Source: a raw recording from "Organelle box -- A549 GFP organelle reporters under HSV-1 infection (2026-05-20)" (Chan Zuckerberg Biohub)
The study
The archive films live A549 human lung adenocarcinoma cells, each well carrying one GFP-tagged organelle marker, either uninfected or infected with mCherry-tagged herpes simplex virus 1 (HSV-1) at MOI 3, so that organelles can be followed with and without infection.

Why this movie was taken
It is one uninfected control field (well A4; 9 control fields and 16 infected fields have this marker). Four panels show the same field. Top left: GFP-tagged VPS35, a marker for retromer / endosomes, as a maximum projection that may not span the full cell depth. Top right: label-free phase, one plane. Bottom left: the mCherry channel, which reports virus in infected wells, one plane. Bottom right: Hoechst (DNA), one plane. There are 8 frames, at 0, 3, 6, 9, 12, 15, 18 and 21 h after virus was added to the infected wells. Spinning-disk confocal, 0.349 µm per pixel. Fluorescence is shown at gamma 0.7 with fixed contrast; the brightest parts can saturate. Bleaching, drift and focus are not corrected. Cells can move, divide or detach unseen between frames. The field was not chosen for what it shows and may be uneventful.

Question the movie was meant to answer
Without infection, what do the VPS35 signal, the cells and their nuclei look like over 21 h, and what, if anything, changes?

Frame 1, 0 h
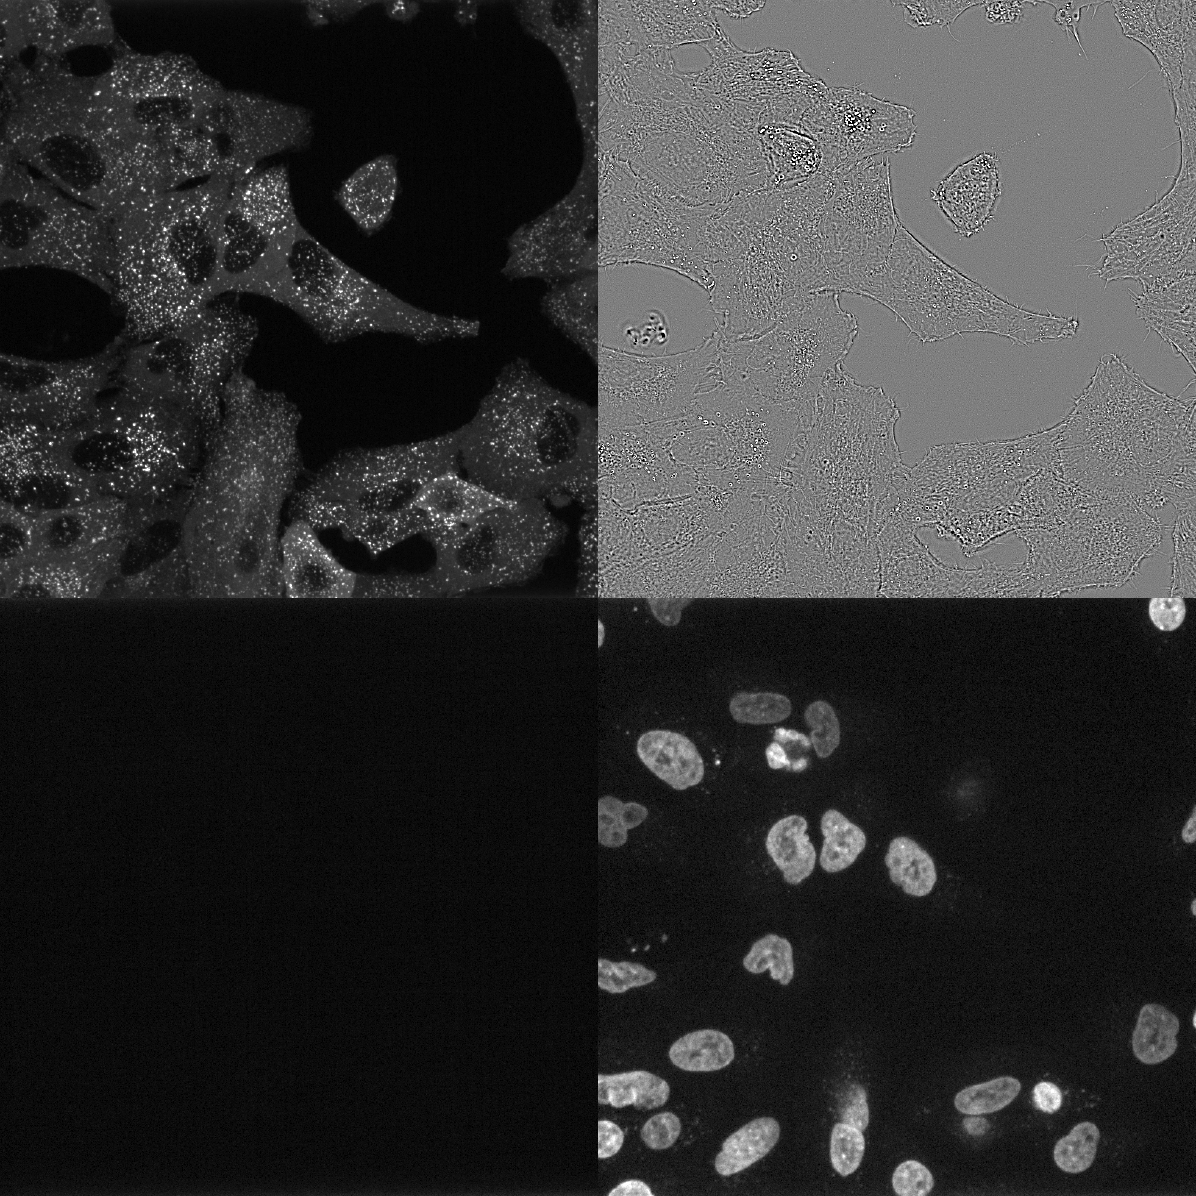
These A549 cells are an epithelial tumour line growing as a flat, incomplete sheet, and they carry GFP-tagged VPS35, a core subunit of retromer. From other work, retromer is recruited to endosomes by Rab7a and SNX3, and sorts receptors back to the Golgi or the cell surface (PMC6031384) and so away from lysosomal degradation. Without virus, this field tests how much that endosome population, the cells and their nuclei change through growth and movement alone.

At the start, VPS35 sits on discrete endosomes, on the order of a hundred resolved per cell, over a dimmer cytosolic pool, and it is largely excluded from the nuclei. Cells differ: some hold dense or larger puncta beside the nucleus, others fine, scattered ones. Many cells are well spread, with free edges and one long tapering protrusion facing open substrate, about a third of the field, so there is room to migrate and divide. A compact, isolated cell has a blurred nucleus, probably because it is thicker and its nucleus lies above the imaged plane.

Most nuclei are in interphase, though some are indented or lobed. One compact cell has clumped, ring-like chromatin, either a prometaphase ring or a dying nucleus; one frame cannot decide. A vesicular remnant in a gap suggests earlier cell death. The mCherry channel is dark, as expected without virus.

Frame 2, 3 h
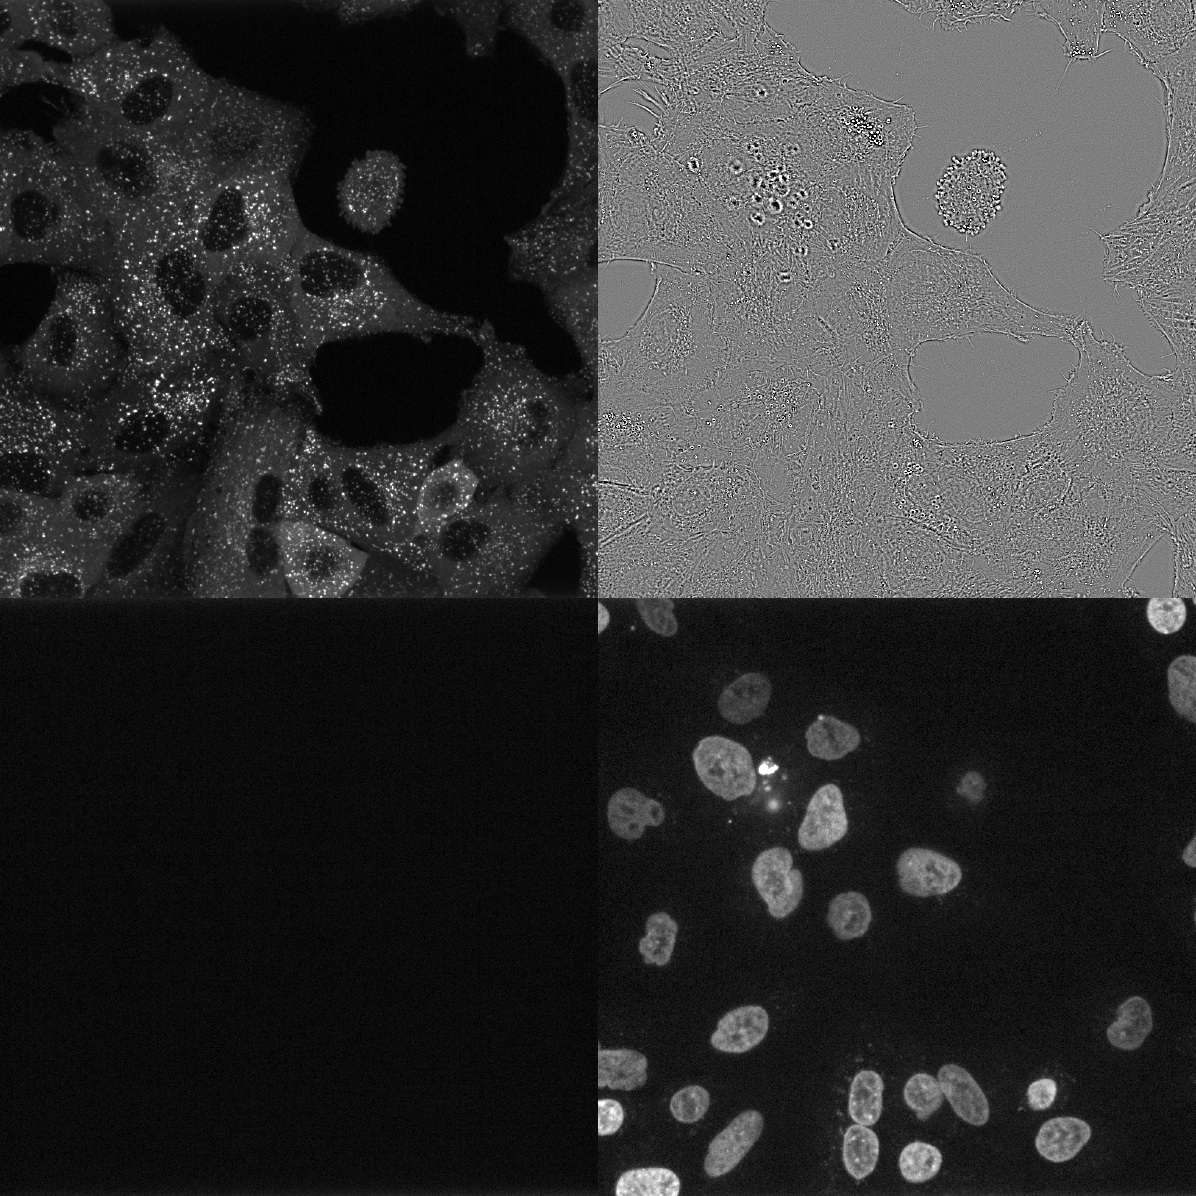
The sheet is closing most of its gaps by spreading and migrating, while one cell has died. The tapering cell now touches the cells across the gap, turning an open bay into an enclosed hole. Another cell has moved into the left-hand gap, where the old vesicular remnant is no longer seen, and the small lower gap has filled; open substrate falls from about 34% to 27% of the field. Movement also works the other way: near the upper left, a covered area has been exposed, leaving a gap of roughly 350 µm² with thin strands that look like retraction fibres. Nuclei shift and change shape as the cells carrying them move.

The clumped chromatin seen at 0 h has become a small, very dense mass with scattered fragments, amid a cluster of vesicles in phase. This fits apoptosis, so the dying-nucleus reading now looks better than prometaphase: no daughter pair is visible there. The vesicles overlie or sit within neighbouring cells, so engulfment is possible but not shown.

The isolated cell has rounded and become coarsely granular or blebbed. Its small, dim nucleus shows no clear mitotic condensation, so its fate is open.

Across the surviving sheet, VPS35 stays punctate, so its endosomal association persists while cells rearrange. The mCherry channel remains dark.

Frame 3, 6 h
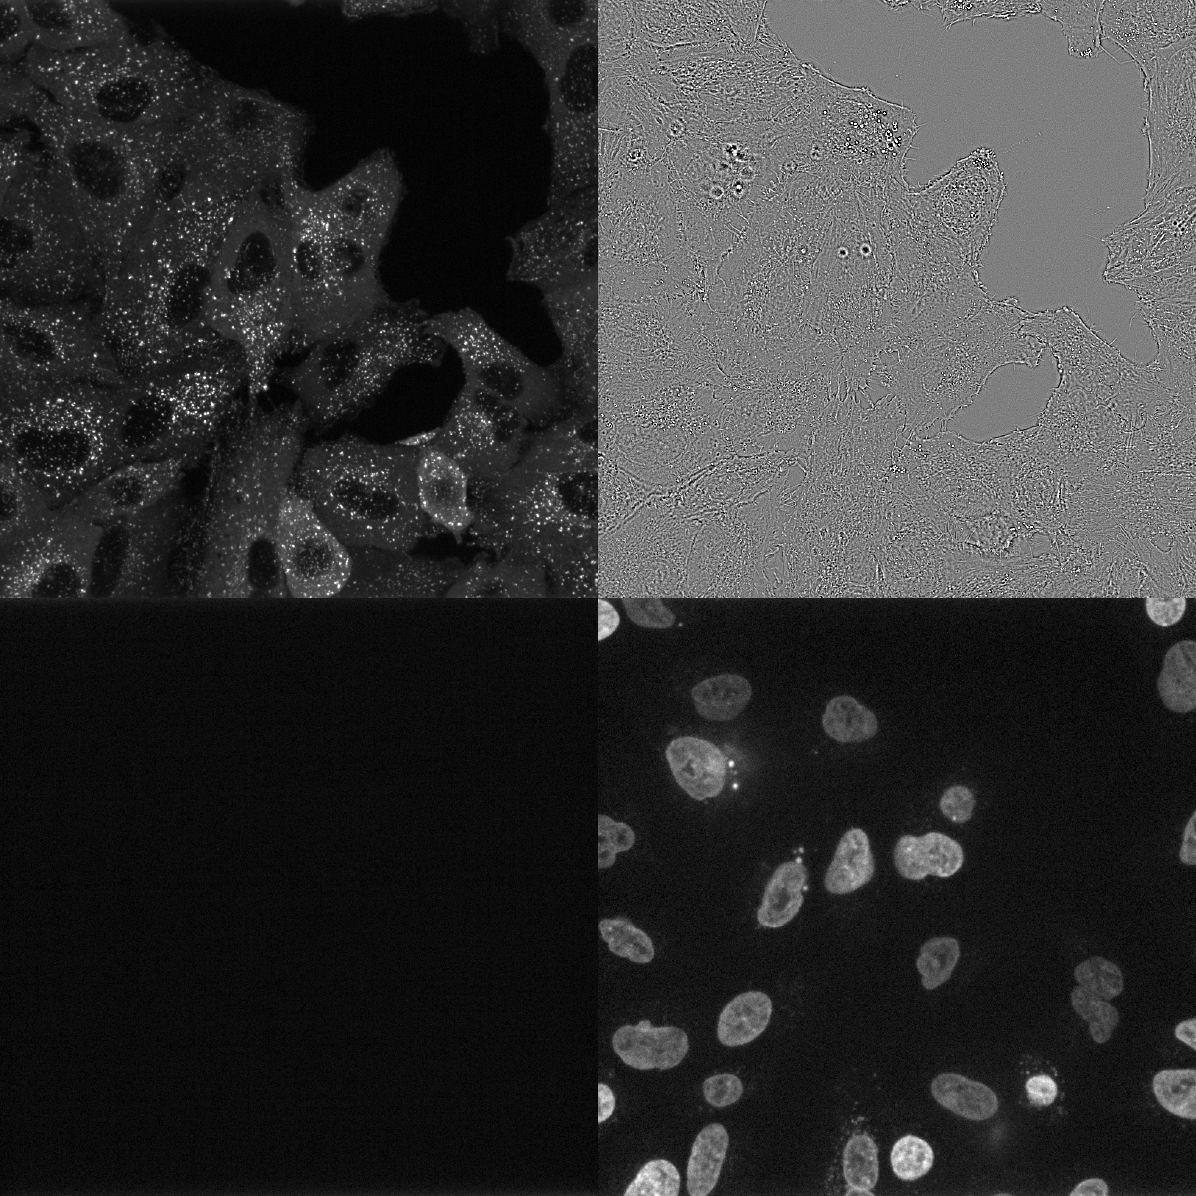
The sheet keeps closing its gaps, and the isolated cell seems to have joined it. That rounded cell is gone from the open substrate. A flattened cell with a similarly small, round nucleus now sits at the nearby free edge, so the rounding was probably reversible and the cell respread, though migration by another cell or detachment between frames cannot be excluded. Cells around the enclosed hole have spread inward, reducing it from about 1,800 to 800 µm², and the upper-left gap has nearly closed. In the lower right, a small new gap has opened beside a raised, granular cell whose dim DNA lies out of the plane; it may be retracting or rounding for division.

The dense apoptotic chromatin has dwindled to a few bright fragments beside a surviving nucleus, with fewer vesicles in phase. Uptake and digestion by neighbours would explain this, but dispersal or a shift out of the plane would too.

Right of the hole, overlapping nuclear profiles lie where one indented nucleus was before; division, a cell moving in or deeper lobing are all possible.

VPS35 remains on discrete endosomes, clustered beside some nuclei, with no sheet-wide redistribution. mCherry stays dark.

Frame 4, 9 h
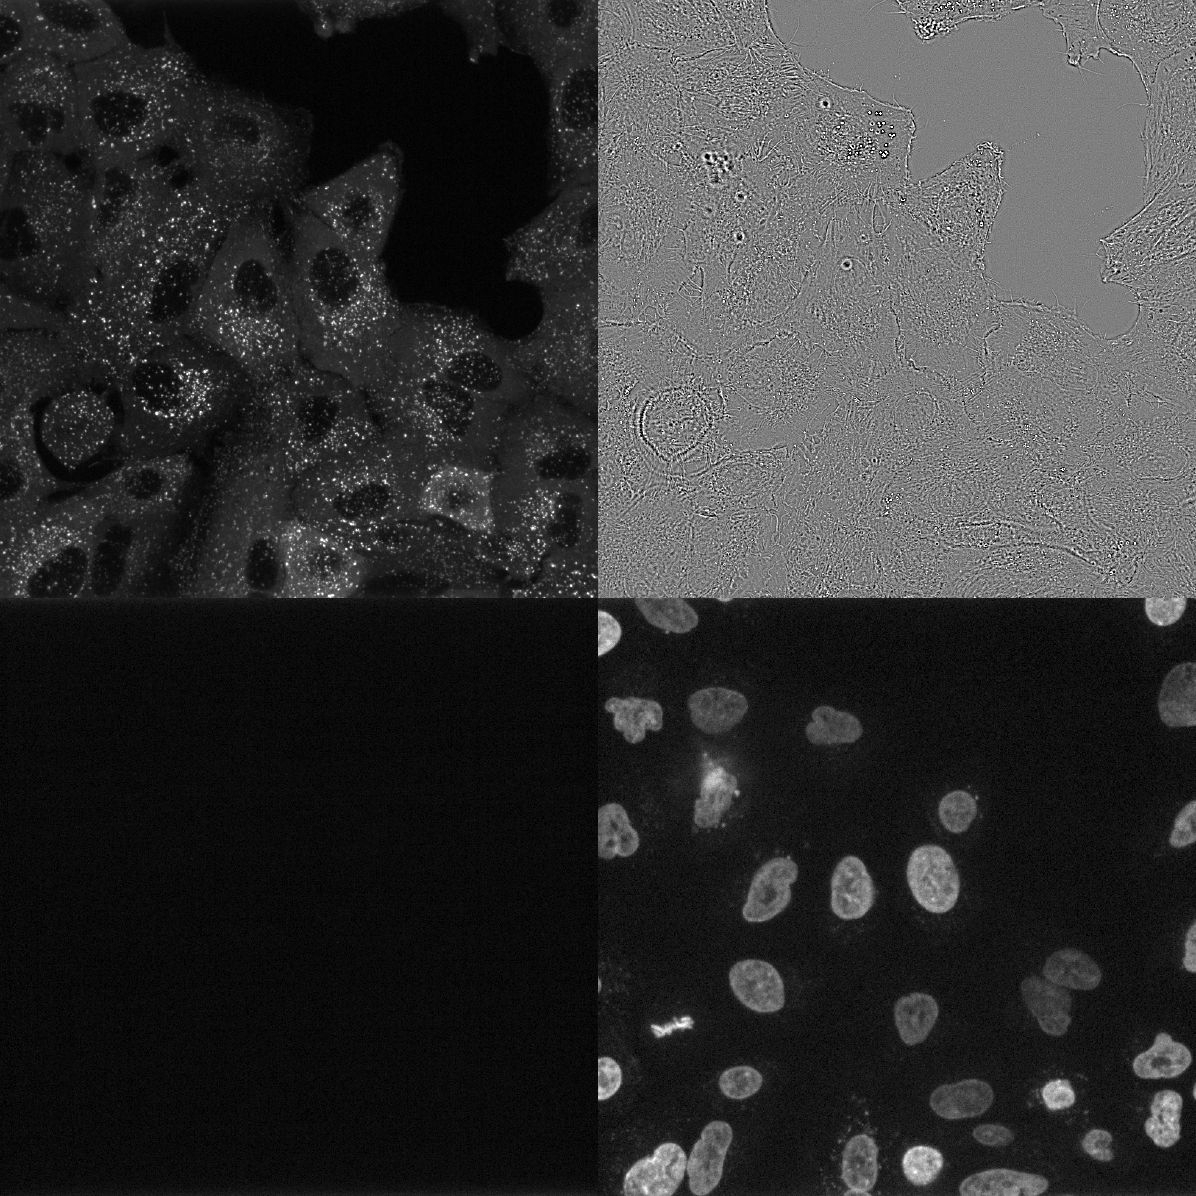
A cell in the lower left has entered mitosis, the first clear sign that this sheet is proliferating. Its chromatin forms a dense, slightly ragged bar with no interphase nucleus, fitting a metaphase plate seen edge-on. The cell has rounded and drawn away from its neighbours. It probably arose from the large indented nucleus there at 6 h. VPS35 puncta fill its interior, so retromer stays on endosomes, which are probably dispersed ready for sharing between daughters.

By the old apoptotic debris, one large nucleus has given way to two irregular ones, one ragged and overlapping bright DNA material. They may be newly re-formed daughters, but an incoming cell or nuclear damage is possible.

The enclosed hole has closed completely as neighbours spread across it. Beside it, the overlapping profiles now look like two nuclei, weakening the deeper-lobing reading; division or a binucleate cell remains possible. Elsewhere VPS35 stays punctate, often beside nuclei, and mCherry is dark.

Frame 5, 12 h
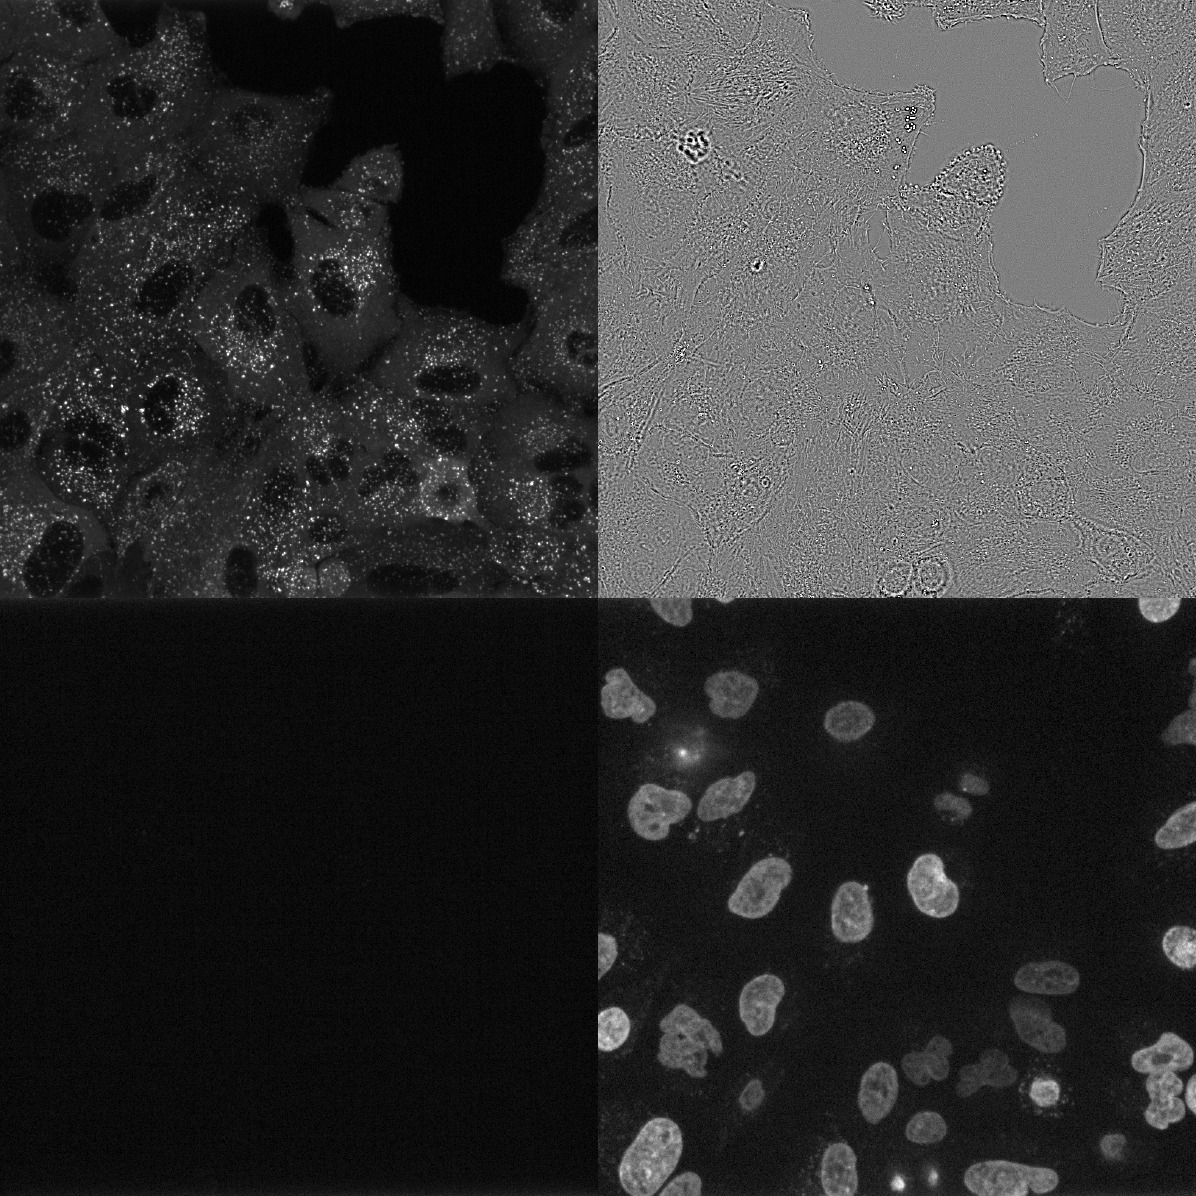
The sheet is now dividing at several places, but one mitosis may have gone wrong. The metaphase cell of 9 h has respread, yet its site holds a single large, deeply lobed nucleus instead of two clear daughters. Failed segregation or mitotic slippage, with the envelope re-forming around one chromatin mass, would explain this; closely overlapping daughters could look similar.

Near the lower margin, two rounded cells sit side by side, each with compact, bright DNA, fitting late mitosis, probably of the round nucleus there earlier. Above them, two matched, dim, lobed nuclei are probably recent daughters still reshaping.

At the free edge, the small round nucleus is replaced by two smaller, dim bodies in a bulging, granular cell. Division or nuclear fragmentation is possible.

The ragged nucleus by the apoptotic debris now looks smooth and separate from it, weakening the damage reading.

VPS35 puncta surround the lobed nucleus and persist across the sheet, so retromer still associates with endosomes after mitosis. mCherry remains dark.

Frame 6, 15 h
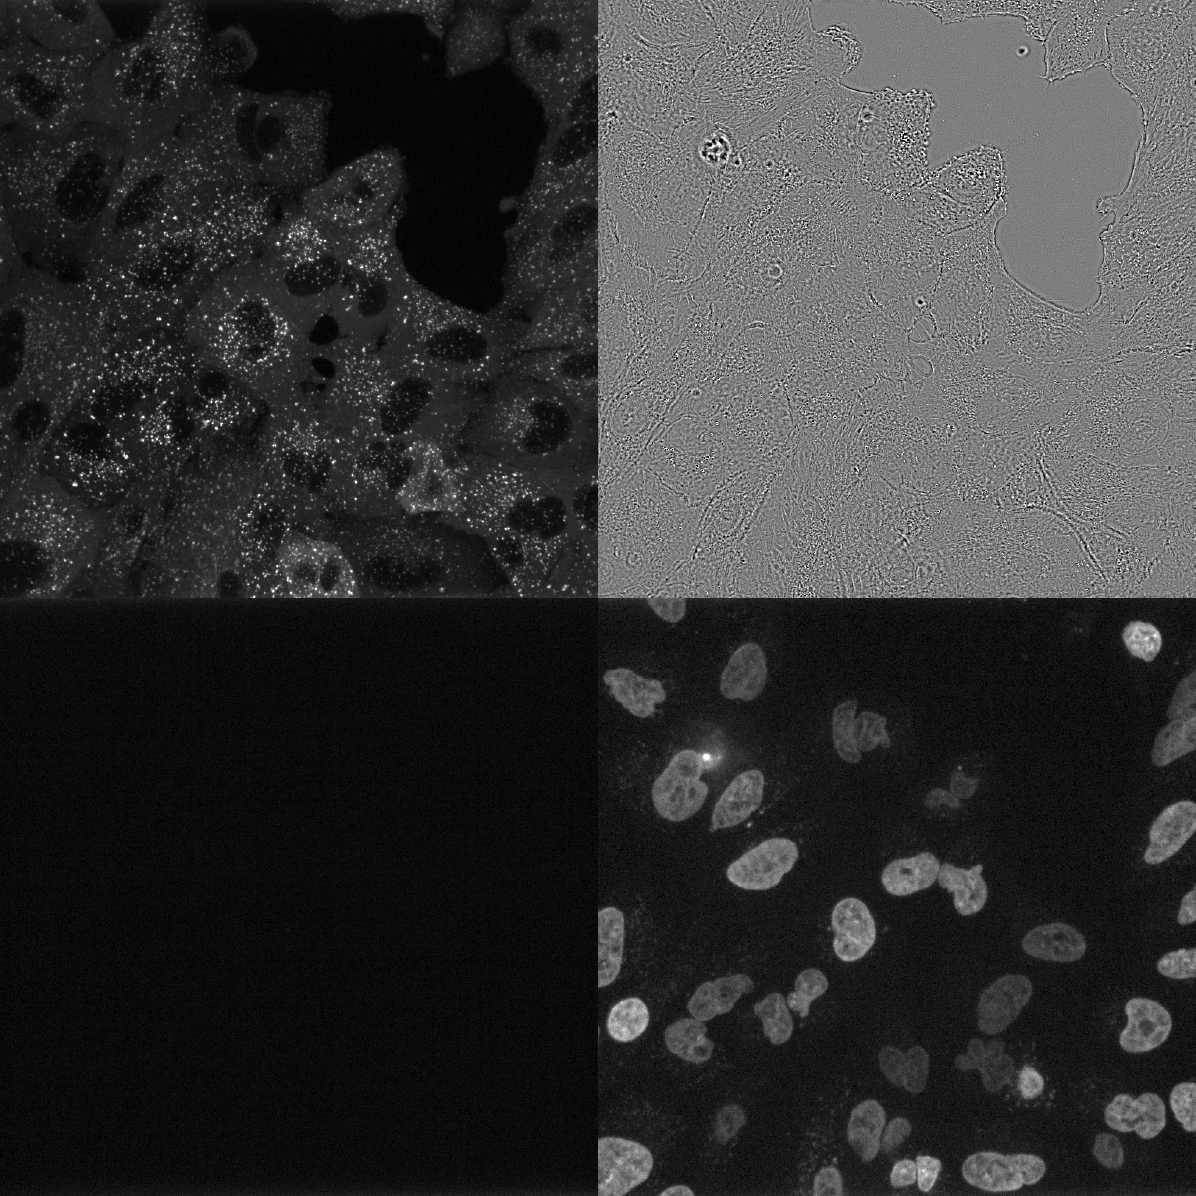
Division has become the main change in the sheet, and several daughter pairs are now re-forming interphase nuclei. Near the free edge, two single nuclei have each given way to a close-set pair, and a third pair now lies right of the lobed nucleus of 12 h. Mitosis between frames best explains them, though cytokinesis is not visible. The rounded cells at the lower margin have flattened and their compact DNA has expanded, supporting late mitosis.

The lobed nucleus itself now appears as two separate nuclei, so failed segregation looks less likely than overlapping daughters; a binucleate cell remains possible. The edge cell keeps its two small, dim DNA bodies but is more spread, which argues against rapid apoptosis.

Cells keep advancing into the large gap, narrowing its lower end, while two small VPS35-free holes are probably openings between rearranging cells. VPS35 stays punctate around the new nuclei, so endosomal association persists through proliferation. mCherry remains dark.

